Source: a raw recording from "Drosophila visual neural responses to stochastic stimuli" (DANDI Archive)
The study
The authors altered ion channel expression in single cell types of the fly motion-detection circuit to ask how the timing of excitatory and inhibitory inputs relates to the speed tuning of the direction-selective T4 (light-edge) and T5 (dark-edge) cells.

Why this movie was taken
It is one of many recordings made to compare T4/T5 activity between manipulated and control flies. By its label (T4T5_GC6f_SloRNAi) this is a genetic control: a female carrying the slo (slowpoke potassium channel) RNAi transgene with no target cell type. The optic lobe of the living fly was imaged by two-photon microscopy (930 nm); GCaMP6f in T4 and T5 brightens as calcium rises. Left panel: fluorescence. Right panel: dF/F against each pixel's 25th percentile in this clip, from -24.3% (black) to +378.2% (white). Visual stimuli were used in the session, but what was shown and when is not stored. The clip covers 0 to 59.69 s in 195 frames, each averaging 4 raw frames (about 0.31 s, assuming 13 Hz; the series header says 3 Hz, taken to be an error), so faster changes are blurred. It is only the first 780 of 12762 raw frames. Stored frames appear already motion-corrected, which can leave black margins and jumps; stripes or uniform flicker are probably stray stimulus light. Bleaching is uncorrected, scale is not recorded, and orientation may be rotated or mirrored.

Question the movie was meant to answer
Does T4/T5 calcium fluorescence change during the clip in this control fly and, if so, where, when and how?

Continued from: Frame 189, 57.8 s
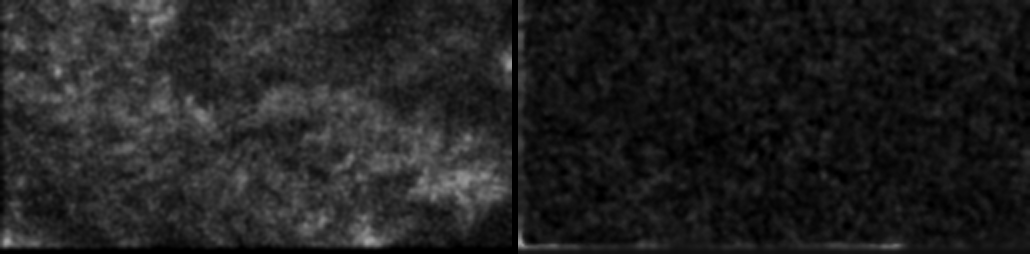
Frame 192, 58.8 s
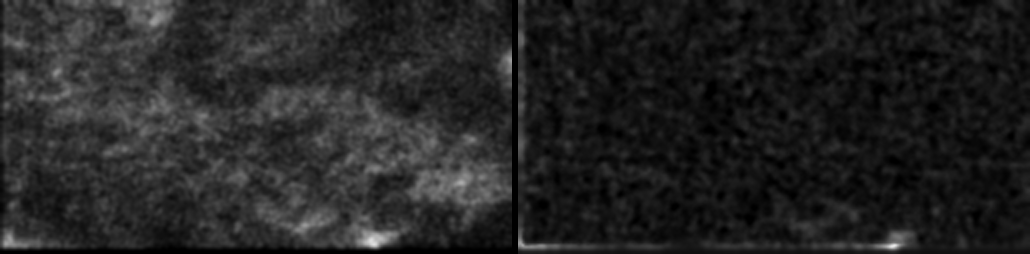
A fifth bout of T4/T5 activity may be starting at the neuropil margin. The population stays at rest through 58.5 s. By 58.8 s, a small structure with high basal GCaMP6f at the very edge of the imaged tissue has brightened, and a faint, curved group of processes just inside it has risen slightly above the flicker. The two rise together within about 0.3 s, which fits calcium entering neighbouring processes as an edge reaches their receptive fields. The same place opened the first sweep at 10.8 s, exactly 48.0 s earlier, and there too a slow rise in background came first. A stimulus cycle of four 12 s presentations would bring the first edge back now.

The evidence is weaker than for earlier waves. The bright spot adjoins the motion-correction rim, where a small tissue shift could move it further into view, and the inner group is only faint. The rest of the neuropil keeps its texture and baseline, which favours calcium. A hand-off to neighbouring processes in the next frames would support a real wave.

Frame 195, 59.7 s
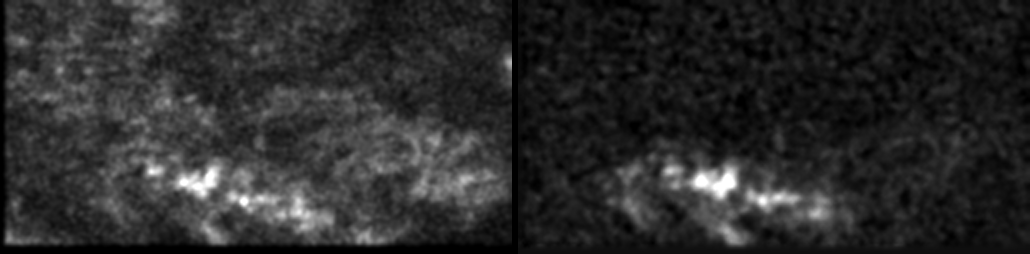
A fifth wave of T4/T5 activity is now clear, and it repeats the first. By 59.1 s the faint group of 58.8 s has become a strong chain of varicosity-like spots. By 59.4 s it has grown into a dense cluster with weaker processes ahead, while the edge structure falls almost to rest although the motion-correction rim persists. That structure's signal was therefore probably calcium at the rear of the wave, not just tissue movement. By 59.7 s the peak has passed to processes ahead, away from the margin, and the dense cluster has dimmed to a broken chain, again as expected if an edge crosses successive receptive fields.

Each of these three frames matches the frame 48.0 s earlier, at 11.1, 11.4 and 11.7 s, almost spot for spot, down to the oblique neurites beside the cluster. The second, third and fourth waves do not share that fine pattern. The same T4/T5 cells have therefore fired in the same order at the same pace, which a spontaneous wave would hardly do. With onsets near every 12 s and a full return after four, a cycle of four moving-edge presentations is by far the likeliest cause, though the stimulus record is missing.

The rear is not yet silent, so neighbouring responses overlap or calcium is still being cleared. The clip ends before this wave does.

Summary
T4 and T5 cells combine inputs offset in space and time, so motion in their preferred direction depolarises them and lets calcium in. Because they are arranged retinotopically, an edge crossing the visual field should activate neighbouring columns in turn. Here the population was mostly at rest, with five short waves first visible at about 10.8, 22.8, 33.5, 45.5 and 58.8 s. In each, calcium rose several-fold in a group of processes within about 0.3 to 0.6 s, then passed to others while the first dimmed in place. The four complete waves lasted about 2 s and left no visible rebound or afterdischarge; the fifth was still running when the clip ended at 59.7 s. The first, second and fifth waves ran from the neuropil margin inward; the third and fourth ran back toward it. The fifth repeated the first almost spot for spot, 48.0 s later. One branched neurite behaved differently, holding high calcium from about 32.3 to 33.5 s. Functional Slowpoke probably helps end each response, but this movie does not test that.

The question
The movie answers this well for where, when and how. T4/T5 fluorescence clearly changes: the neuropil is near baseline at 0.0 and 13.2 s, a branched neurite is active at 32.3 s, a compact group and its flanking band at 46.2 s, and a chain of varicosities at 59.7 s. The changes are brief, local and travelling, and are separated by roughly 6 to 11 s of rest. Stable texture elsewhere argues against movement as the main cause. The exact repeat, and bursts at close to the same times in other flies of the dataset, make visual stimulation the cause in all likelihood, although the stimulus itself is not recorded. Layers and directions in the visual field remain unassigned, and one control fly cannot show an effect of slo.

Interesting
First, the even background stepped up around the first and third waves, down around the second and fourth, and began to rise before the fifth, by similar amounts in dim and bright tissue. If this is stray screen light, the cycle was light edge, dark edge, then both reversed, so T4 carried waves one, three and five and T5 waves two and four. T4 and T5 barely respond to full-field flashes in controls elsewhere (PMC13211874), so the brightness step alone should not drive the waves. I am fairly confident of the four-part cycle, moderately of the light and dark assignment. Stimulus timestamps, or separate T4 and T5 driver lines, would test it.

Second, the first and third waves crossed much of the same neuropil in opposite order, yet their bright varicosities did not coincide. Separate cells thus seem to serve opposite directions side by side, as direction-selective subtypes should. Confidence is moderate; averaging responses to many repeats would settle it.

Third, the branched neurite's plateau of over a second began before the third wave, on the side from which that wave entered. It may be an early, prolonged response to the same edge, or spontaneous activity of one cell. It was seen once, so confidence is low. The next presentation of the same edge, outside this clip, would decide.

